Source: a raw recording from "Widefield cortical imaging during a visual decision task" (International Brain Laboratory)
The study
A head-fixed mouse turns a wheel to report the side of a grating while calcium-dependent fluorescence of the dorsal cortex is imaged in widefield. The record holds similar excerpts from other days and mice; the collection pairs cortical imaging with task behaviour.

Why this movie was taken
It is one session's excerpt, not chosen for what it shows, so it may be uneventful. Left: raw fluorescence under 470 nm light. Right: change from the excerpt's mean (mid-grey none, white +6%, black -6%), not corrected for blood flow, so changes may be neural or vascular. 417 frames, 0 to 40.0 s (about 0.1 s apart); one contrast for the whole movie. Scale, orientation and mouse line (hence the indicator) are not recorded. Grating onsets (side, contrast; outcome time): 1.4 s right 25% (reward 1.7); 4.4 right 25% (reward 4.7); 7.4 left 100% (reward 7.7); 10.3 left 100% (reward 10.6); 13.1 right 12.5% (error 13.5); 18.1 right 25% (reward 18.3); 20.8 right 100% (reward 21.1); 23.7 right 25% (reward 23.9); 26.6 right 6.25% (error 26.9); 30.5 right 100% (reward 30.7); 33.3 left 100% (reward 33.6); 39.8 left 100% (reward 40.0).

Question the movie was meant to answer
Does cortical fluorescence change over the excerpt, where and when, and is any change related to gratings, their side or contrast, or trial outcomes?

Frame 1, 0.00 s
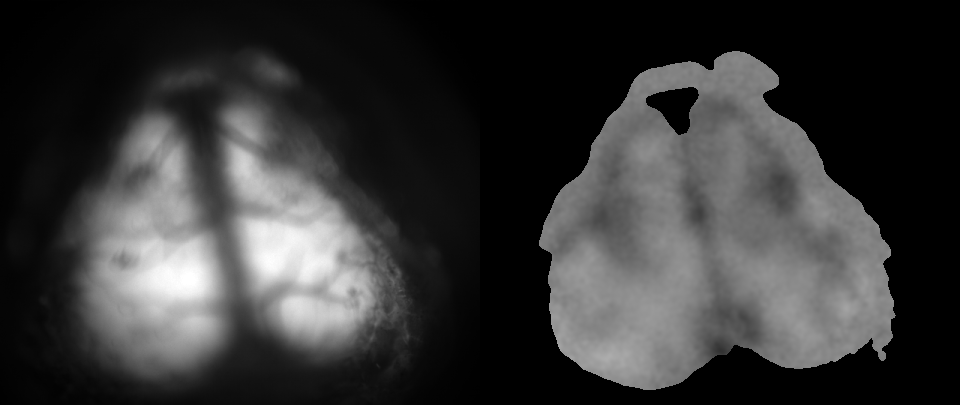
The dorsal cortex of a head-fixed mouse is being imaged through its whole width: two hemispheres meet at the midline, where the superior sagittal sinus and its branches absorb light and stand out as dark bands in the raw fluorescence. The broad end is probably posterior, with visual and retrosplenial cortex, and the narrow end frontal and motor cortex. When neurons fire, calcium enters and the indicator brightens, so each pixel pools many cell bodies, dendrites and axons. Haemoglobin absorbs both the excitation and emitted light, so a rise in blood volume can dim the signal without any fall in firing. In this task a grating should drive visual cortex, chiefly opposite its side, and turning the wheel and receiving reward should recruit wider networks; the excerpt tests whether that shows.

No grating has appeared yet; the first comes at 1.4 s. Cortex is near its excerpt average, but not uniform: the posterior areas sit close to or slightly above the mean, while a lateral patch in each hemisphere, probably in sensorimotor cortex, is a few percent below. The midline and its posterior end are also low, and because they follow the large veins, blood volume probably contributes there. One frame cannot separate these sources, or tell rest from the tail of earlier activity.

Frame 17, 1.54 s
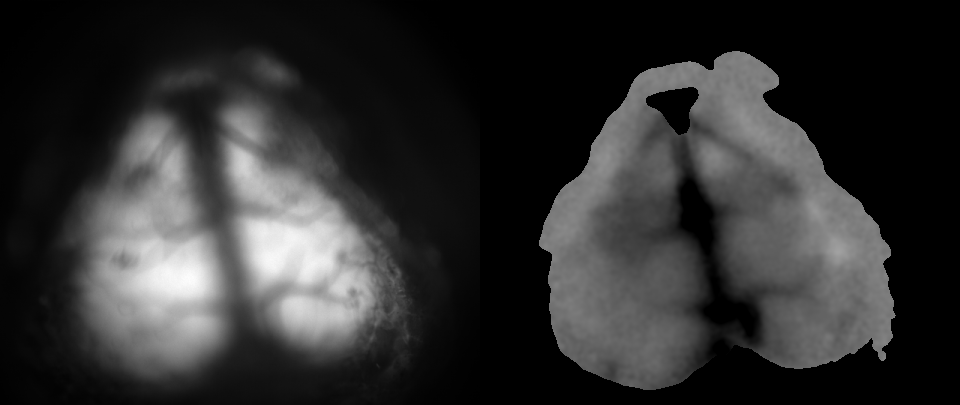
The large veins take over the signal before the first grating arrives. The paired sensorimotor patches deepen together by 0.29 s and have partly recovered by 0.48 s. This quick, symmetric swing fits a change in neural activity, perhaps around a movement. At 0.48 s the paired frontal veins and the sinus brighten for about 0.1 s, so that frontal rise follows vessels more than cortex and is mainly vascular.

By 0.77 s the superior sagittal sinus has dropped to about 6% below its mean, and the loss then spreads along its tributaries and posterior end through 1.54 s. That vessel-shaped pattern points to more absorbing blood rather than neurons falling silent, and the vessels stay in register, so the brain sliding sideways does not explain it. Its abrupt onset is fast for blood flow following local firing; a postural or pressure change is possible.

The right 25% grating has been on for only about 0.14 s, and neither visual cortex shows a clear response. A small lateral posterior bright spot in one hemisphere was already present at 1.25 s, so the grating did not start it.

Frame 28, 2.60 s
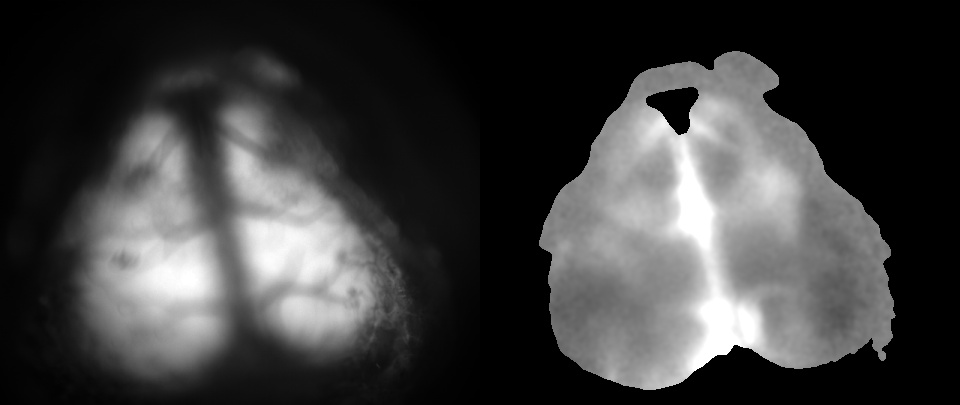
The large veins reverse abruptly just before the first reward: the superior sagittal sinus goes from more than 6% below its mean at 1.54 s to above it at 1.63 s and beyond +6% at 1.73 s, and its tributaries and the medial cortex brighten too. This is too fast for blood flow recruited by local firing. Venous blood pushed out by a pressure change as the mouse moves fits better, since the sinus keeps its place while its whole width brightens. It then drops below its mean for about 0.1 s at 2.50 s and is back above +6% at 2.60 s, so this was not a single reward-locked event.

Away from the large veins, the sensorimotor cortex of one hemisphere stands out at 1.92 s and stays raised through 2.21 s; a patch in the opposite hemisphere emerges at 2.60 s. These diffuse, alternating patches probably include calcium activity from wheel turning, licking or posture, though no behaviour is visible here.

Lateral posterior cortex shares the brief global rise, then falls below its mean, more on the presumed right. The presumed left side, opposite the grating, gains about 2% on its counterpart, but without a distinct spot, so the venous swing cannot be excluded as the cause.

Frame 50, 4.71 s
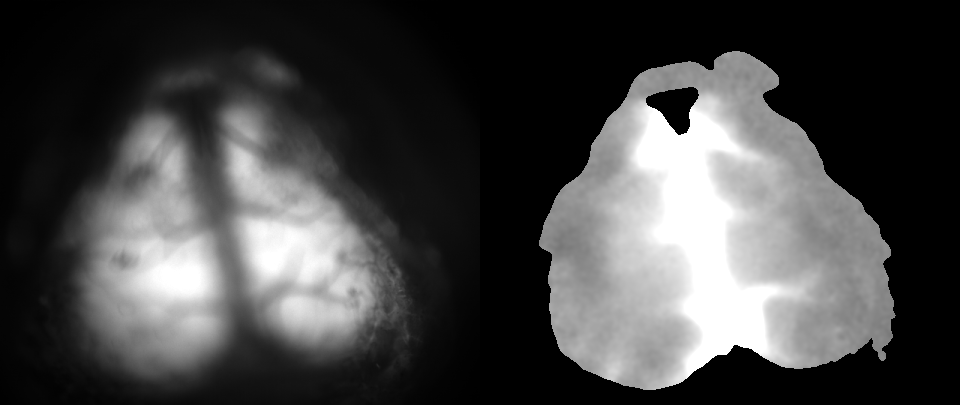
The cortex and large veins go through another full swing, and this time the two separate. While the superior sagittal sinus is bright, one hemisphere's frontal-lateral patch peaks near 2.98 s, then a broad sensorimotor band lights up in the other by 3.27 s. By 3.65 s the sinus has fallen slightly below its mean, yet that sensorimotor cortex stays raised, with a weaker counterpart opposite. A patch that outlasts the venous change and ignores vessel outlines is probably largely calcium activity, perhaps tied to limb or licking movements.

Frontal and sensorimotor cortex then dim, deepest at 4.3–4.5 s, with the sinus low too. This task normally requires the wheel to be still for 0.4–0.7 s before each grating (PMC8137147), so the dip may reflect quiet. The sinus starts to rise at 4.62 s, before the second reward, and by 4.71 s it and its tributaries exceed +6%, repeating the first trial. Because they also brightened around 3 s without a grating, movement-driven venous pressure explains this better than vision. Visual cortex shows no clear one-sided response; its slight bilateral rise at 4.33 s precedes the grating.

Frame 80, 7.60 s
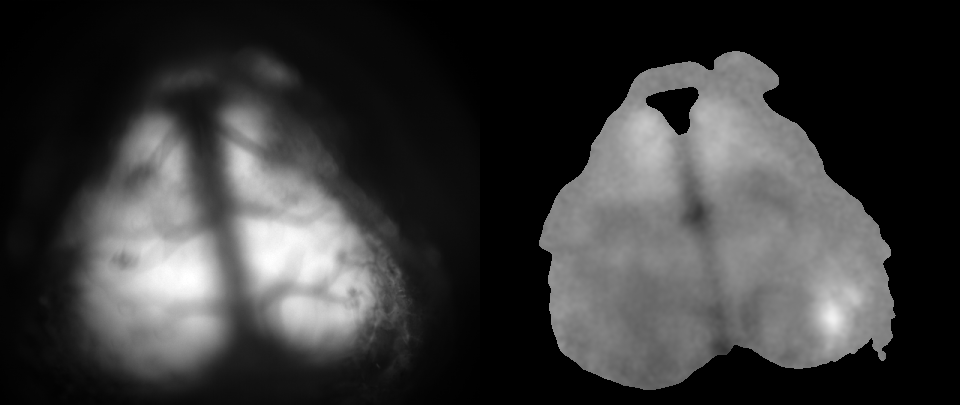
Visual cortex now gives the clearest candidate stimulus response so far. A faint lateral posterior patch in one hemisphere is already slightly raised at 7.31–7.40 s, before and at the onset of the left 100% grating; it then brightens from about 1% to 3% at 7.50 s and 4.5% at 7.60 s, before reward, while its counterpart stays slightly below the mean. If the narrow end is frontal and the view is not mirrored, this is the right hemisphere, the side opposite the grating. The sinus is still below its mean, and the patch does not follow it, so calcium activity is likely. Posterior cortex also brightened on both sides at 6.15 s, more strongly in this hemisphere and without a grating, and the patch may partly be left over from that, so one trial cannot settle it.

After the second reward, paired focal spots in lateral sensorimotor cortex peak at 5.19 s, away from the bright sinus. They probably reflect mouth-related activity during licking. The sinus falls below its mean by 6.15 s. Sensorimotor cortex then dims on both sides, deepest at about 7.1–7.3 s, while medial frontal cortex rises. This second pre-grating dip fits the enforced quiet, and it has largely recovered by 7.60 s.

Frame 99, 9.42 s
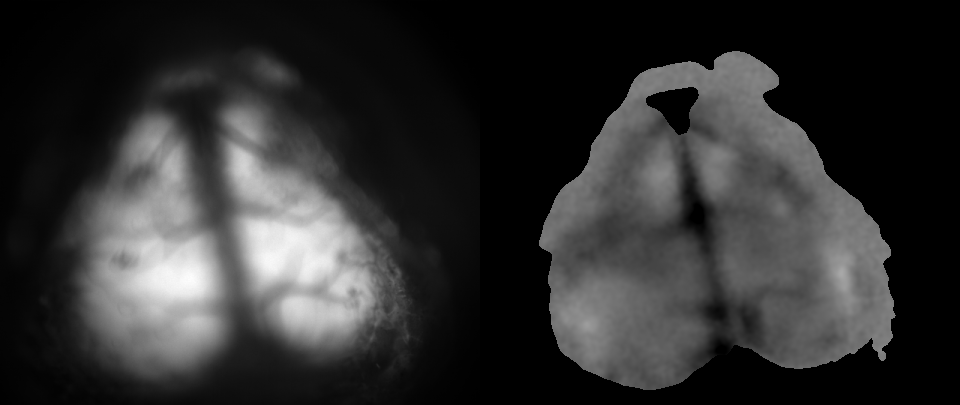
Frontal and sensorimotor cortex undergo their strongest activation so far, just after the reward for the left 100% grating. The sinus and its tributaries flip above +6% at 7.69 s, as the trial is answered, and frontal cortex joins them; by 8.17 s the posterior sinus is falling back toward its mean while frontal and sensorimotor cortex remain saturated on both sides. This is probably largely calcium activity. It narrows by 8.46 s to the frontal poles and paired lateral sensorimotor spots, like those after the second reward, which again suggests licking.

The lateral visual patch strengthens until it saturates at about 7.8–8.1 s, spreading laterally and forward, and the opposite hemisphere joins it, becoming similarly bright by 8.85 s. After a correct turn the grating stays at the centre of the screen for 1 s (PMC8137147), where it could drive both hemispheres; arousal or movement could do the same.

By 9.42 s the sinus is nearly 6% below its mean and much of cortex is dim. Coming 1–2 s after the burst, this fits a delayed rise in blood volume, though the sinus also dimmed before the first grating.

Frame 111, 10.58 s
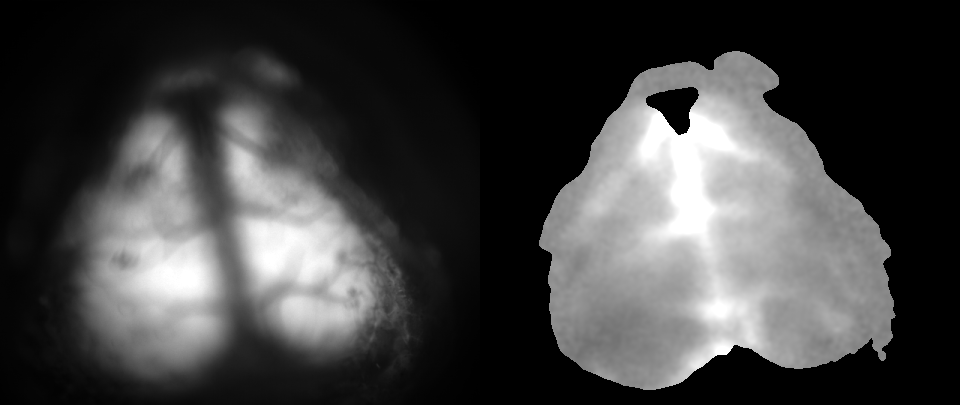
The mouse's cortex goes through a third dip before a grating, then the large veins flip as the trial is answered. Sensorimotor cortex is darkest on both sides around 9.6–9.8 s and only partly recovers, while medial frontal and posterior cortex stay closer to their means. This again fits reduced movement-related activity during the enforced quiet, although more absorbing blood could add to it.

The sinus stays below −6% through 10.38 s, then exceeds +6% by 10.58 s, at about reward time. This is the fourth such rise near a response, so it probably follows the wheel turn or bracing through a change in venous pressure.

Visual cortex does not repeat the compact patch of the previous left 100% trial. About 0.3 s after onset, the same hemisphere is posteriorly only slightly brighter than its counterpart, by about 1.6%, and the venous swing could hide a larger response.

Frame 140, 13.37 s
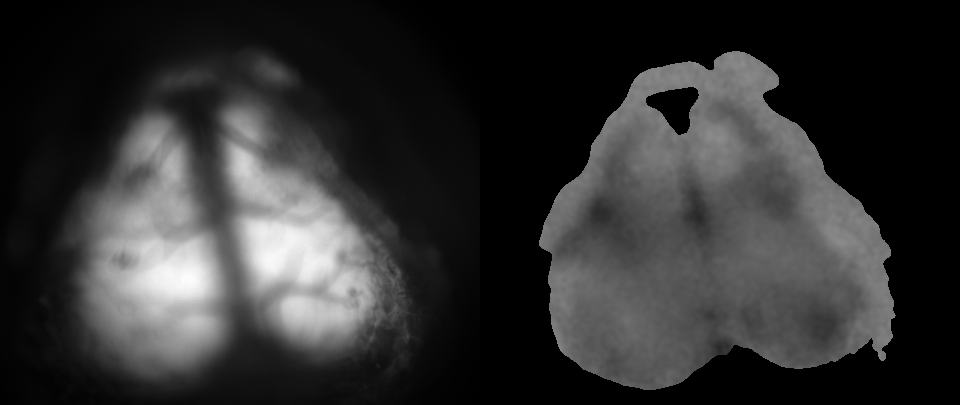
The mouse's frontal and sensorimotor cortex fires another brief, paired burst after the fourth reward. It starts by 10.67 s, and at 11.06 s, about 0.5 s after reward, lateral patches in both hemispheres still exceed or approach +6% while the sinus is saturated. By 11.54 s the patches have largely gone but the sinus stays bright, the reverse of the previous trial's order, so the two are separable. The compact patches are probably calcium activity linked to licking; the sinus change is vascular.

The presumed right visual cortex, opposite the grating, has only a faint posterior-lateral spot at 10.67–10.87 s. Lateral visual cortex is back near or below its mean at 11.06 s on both sides, despite the same grating and outcome as the previous trial. This weakens the idea that a centred grating drove the earlier bilateral visual rise; arousal or movement remains possible.

One hemisphere's frontal-lateral cortex flickers at 12.40 s, then sensorimotor cortex and sinus dim by 12.88 s, a fourth pre-grating dip. At 13.37 s, about 0.3 s into the right 12.5% grating, neither visual cortex brightens; the presumed right one is laterally darker. The sinus has only partly recovered, before the error.

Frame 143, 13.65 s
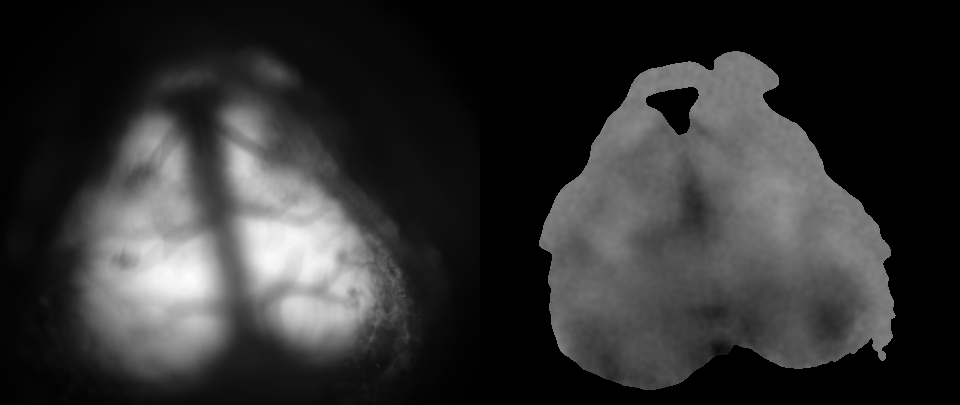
The large veins flip on an error trial too, so reward is not needed for this signal. The superior sagittal sinus and its tributaries jump from slightly below their mean to above +6% by 13.46 s, at or just before the error is registered. They are still bright at 13.56 s and back below the mean by 13.65 s. A reversal within about 0.2 s is too fast for blood flow following local firing. It strengthens the reading that a wheel turn or bracing briefly changes venous pressure.

Sensorimotor cortex loses its pre-grating dip over the same interval and, with the sinus dark again, sits near or slightly above its mean, more so in the presumed right hemisphere. This is probably modest movement-related calcium activity.

Visual cortex shows no positive response about 0.55 s into the right 12.5% grating: lateral posterior cortex is below its mean on both sides, darkest in the presumed right hemisphere, where the dimming preceded the error.

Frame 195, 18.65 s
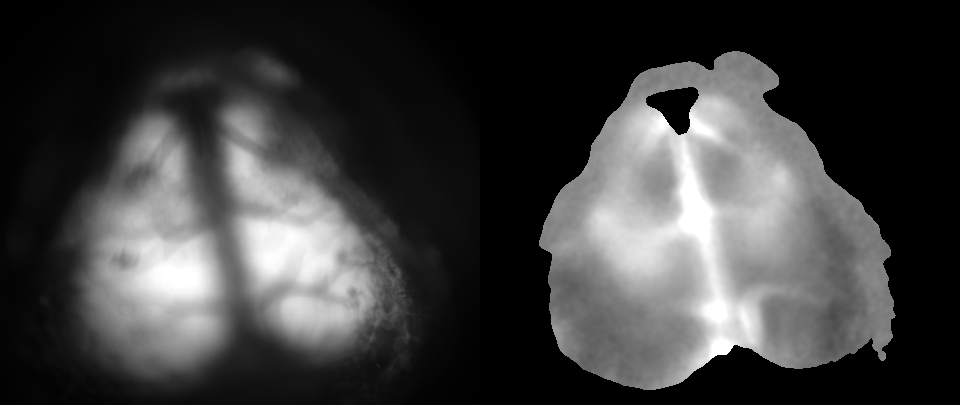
The mouse's cortex and large veins settle into a long quiet state after the error, broken by small events, then flip out of it with the next answer. The superior sagittal sinus stays well below its mean from 14.52 to 17.79 s, deepening to −6% just before the grating, which fits venous blood filling while the animal is still.

Paired lateral sensorimotor patches are dim by 14.52 s and again at about 16.9 s. At 16.15 s, medial sensorimotor and parietal cortex brighten on both sides over the dark sinus, so this is probably neural, perhaps a small movement. At 17.1–17.2 s frontal, medial and parietal cortex lift together as the sinus briefly rises to about −3.5%, perhaps another. Because the dips start seconds before the grating, they probably mark quiescence rather than stimulus preparation.

Medial sensorimotor and parietal patches brighten on both sides at 18.27 s, just ahead of the veins. At 18.37 s, about reward time, the sinus exceeds +6% and frontal, sensorimotor and parietal cortex rise together, saturating in places, through 18.56 s. By 18.65 s the cortex is fading, more slowly in the presumed left hemisphere, possibly reflecting asymmetric forelimb use. Lateral visual cortex remains near or below its mean, with no clear right-grating response.

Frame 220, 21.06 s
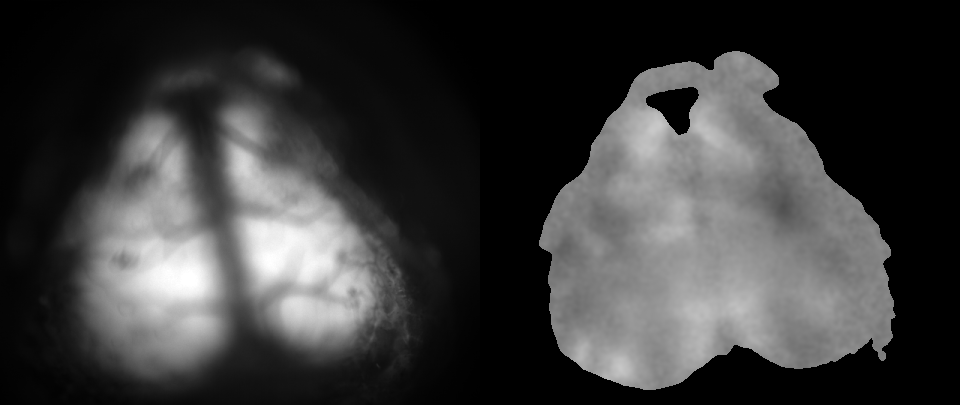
The mouse's visual cortex now gives the mirror image of its earlier candidate response. At 21.06 s, about 0.26 s into the right 100% grating and just before reward, small posterior-lateral spots brighten in the presumed left hemisphere, opposite the grating; they were absent at 20.67 s and have no clear counterpart across the midline. The stronger one lies at the mirror position of the patch in the first left 100% trial. The sinus is near its mean, so vascular change is a poor explanation. Together the two trials support a contralateral calcium response, though the second left 100% trial showed it only weakly.

After the previous reward, the sinus fell back in steps, flickering up near +6% at 18.94 and 19.33 s with no grating, and was dark by 19.62 s. Paired medial sensorimotor and parietal patches then brightened against that dark sinus, as at 16.15 s, probably calcium activity around a small movement. By 20.67 s, lateral sensorimotor cortex was strongly dim on both sides, again before the grating, fitting enforced quiet. Its near-complete recovery by 21.06 s, alongside brighter frontal cortex, probably includes wheel-turn activity, while the sinus's rapid rise suggests movement-driven venous pressure.

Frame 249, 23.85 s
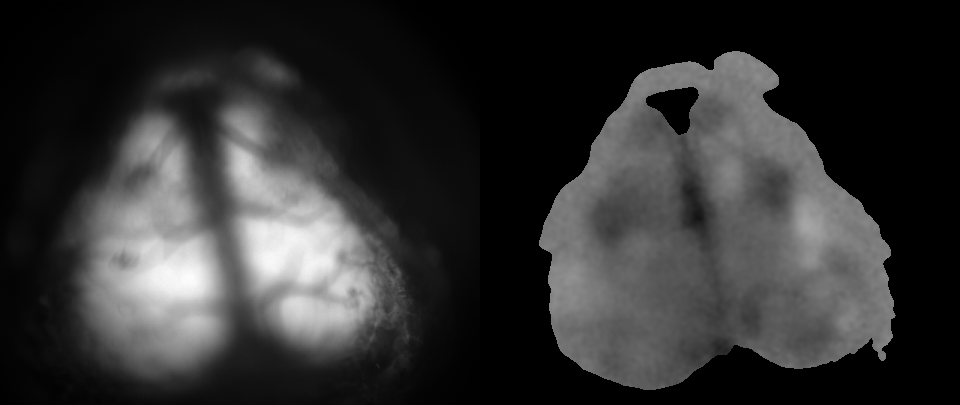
The presumed left sensorimotor cortex fires strongly after the right 100% grating is answered. At 21.54 s, about 0.4 s after reward, it forms a round, saturated patch, with only a smaller frontal-lateral one opposite. The sinus is saturated too, but the patch is not vessel-shaped, so much of it is probably calcium activity. The asymmetry, as at 18.65 s, could reflect right-forelimb use. The patch fades by 22.02 s, while the opposite one outlasts the sinus to 22.50 s, perhaps during licking.

Visual cortex keeps its left posterior-lateral spots, and by 22.50 s posterior-lateral cortex is raised on both sides under a slightly dark sinus. This one-sided then bilateral sequence resembles the first left 100% trial; a centred grating or arousal could explain it.

Frontal and sensorimotor cortex then dim, deepest at 23.37 s, again before the grating. At 23.85 s, only 0.15 s into the right 25% grating, recovery is partial, the sinus remains dark and left visual cortex shows no clear response. A right lateral patch, perhaps somatosensory, brightens.

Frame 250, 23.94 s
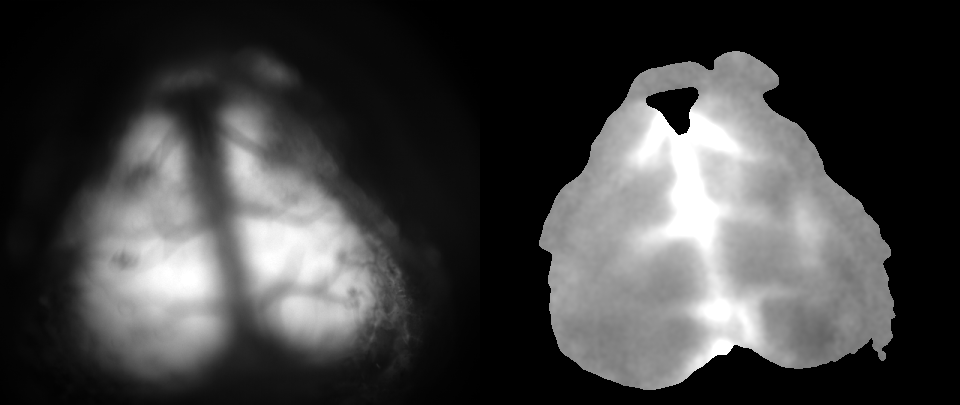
The large veins flip again within a single frame, about 0.1 s, as the right 25% grating is answered. The superior sagittal sinus goes from below its mean to above +6%, together with its frontal, mid-cortical and posterior tributaries, while the cortex between them rises only to around its mean. Blood flow recruited by local firing cannot act this fast, so venous emptying with the wheel turn or bracing remains the better reading. Reward falls at about the same moment, too close to separate.

Sensorimotor cortex loses most of its pre-grating dip on both sides, more completely in the presumed left hemisphere. Some of this may be movement-related calcium activity, but the near-global rise contributes.

Visual cortex shows no new focal response about 0.24 s after onset, near the delay at which the right 100% grating gave left posterior-lateral spots. That fits contrast dependence, although the vascular swing could hide a weak response. The right lateral patch persists but no longer stands out as strongly.

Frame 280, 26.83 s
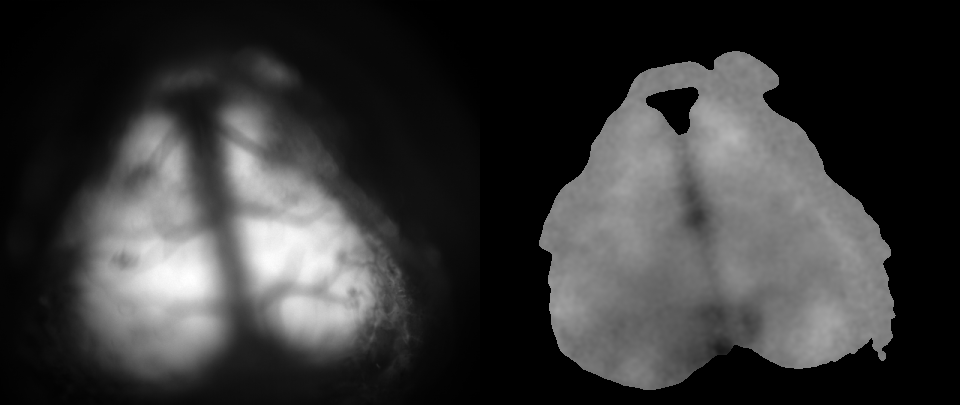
The presumed right frontal-lateral sensorimotor cortex fires a strong, compact burst about 0.5 s after the right 25% reward, saturating at 24.42 s while the sinus is only slightly bright, so it is probably largely calcium activity. A weaker, more lateral patch accompanies it opposite. The right 100% trial favoured the presumed left hemisphere, so this asymmetry does not simply follow grating side, and my right-forelimb suggestion weakens; licking, grooming or a posture change could alternate sides. The sinus saturates again at 24.90 s without a new grating, as the patch fades.

The presumed right visual cortex then brightens at 25.87 s and stays raised at 26.35 s, before any grating and over a dark sinus. Such ongoing activity makes the single-trial response to the first left 100% grating less certain.

Frontal and sensorimotor cortex show the pre-grating dip again at 26.35 s, largely recovered by 26.83 s. About 0.23 s into the right 6.25% grating, left visual cortex shows no clear focal response, and the sinus remains dark just before the error.

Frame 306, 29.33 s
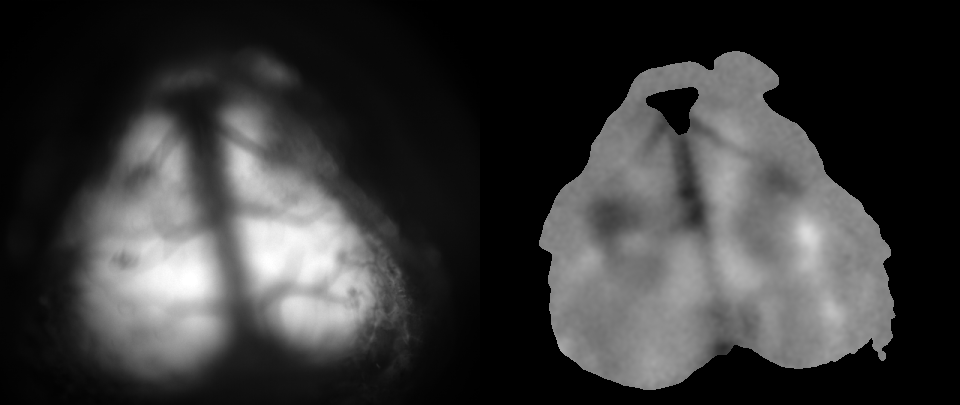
The large veins flip on the second error too. At 26.92 s, as the error is registered, the sinus and its tributaries exceed +6% together with frontal and sensorimotor cortex; the sinus is still bright at 27.02 s and below its mean by 27.12 s, the same brief, unrewarded event as after the first error. It again fits venous pressure changing with the turn or bracing.

The paired sensorimotor areas fire with it and outlast it: compact patches stand out in both hemispheres over a dark sinus from 27.12 s, slightly stronger in the presumed right, and fade by about 27.5 s. They are therefore probably calcium activity, and my licking interpretation weakens, since wheel turning, facial movement or unrewarded licking could also drive them. Visual cortex shows no focal response to the 6.25% grating; after the flip, posterior cortex is mostly below its mean.

The same areas then dim, deepest at 28.46 s and within a broader sensorimotor zone, while posterior cortex is raised. This begins over 2 s before the next grating, fitting quiescence rather than preparation, but a delayed local rise in blood volume after the burst could contribute. By 29.33 s the dip is lifting, as medial parietal cortex and a compact right lateral spot, perhaps whisker somatosensory cortex, brighten, perhaps with a small spontaneous movement.

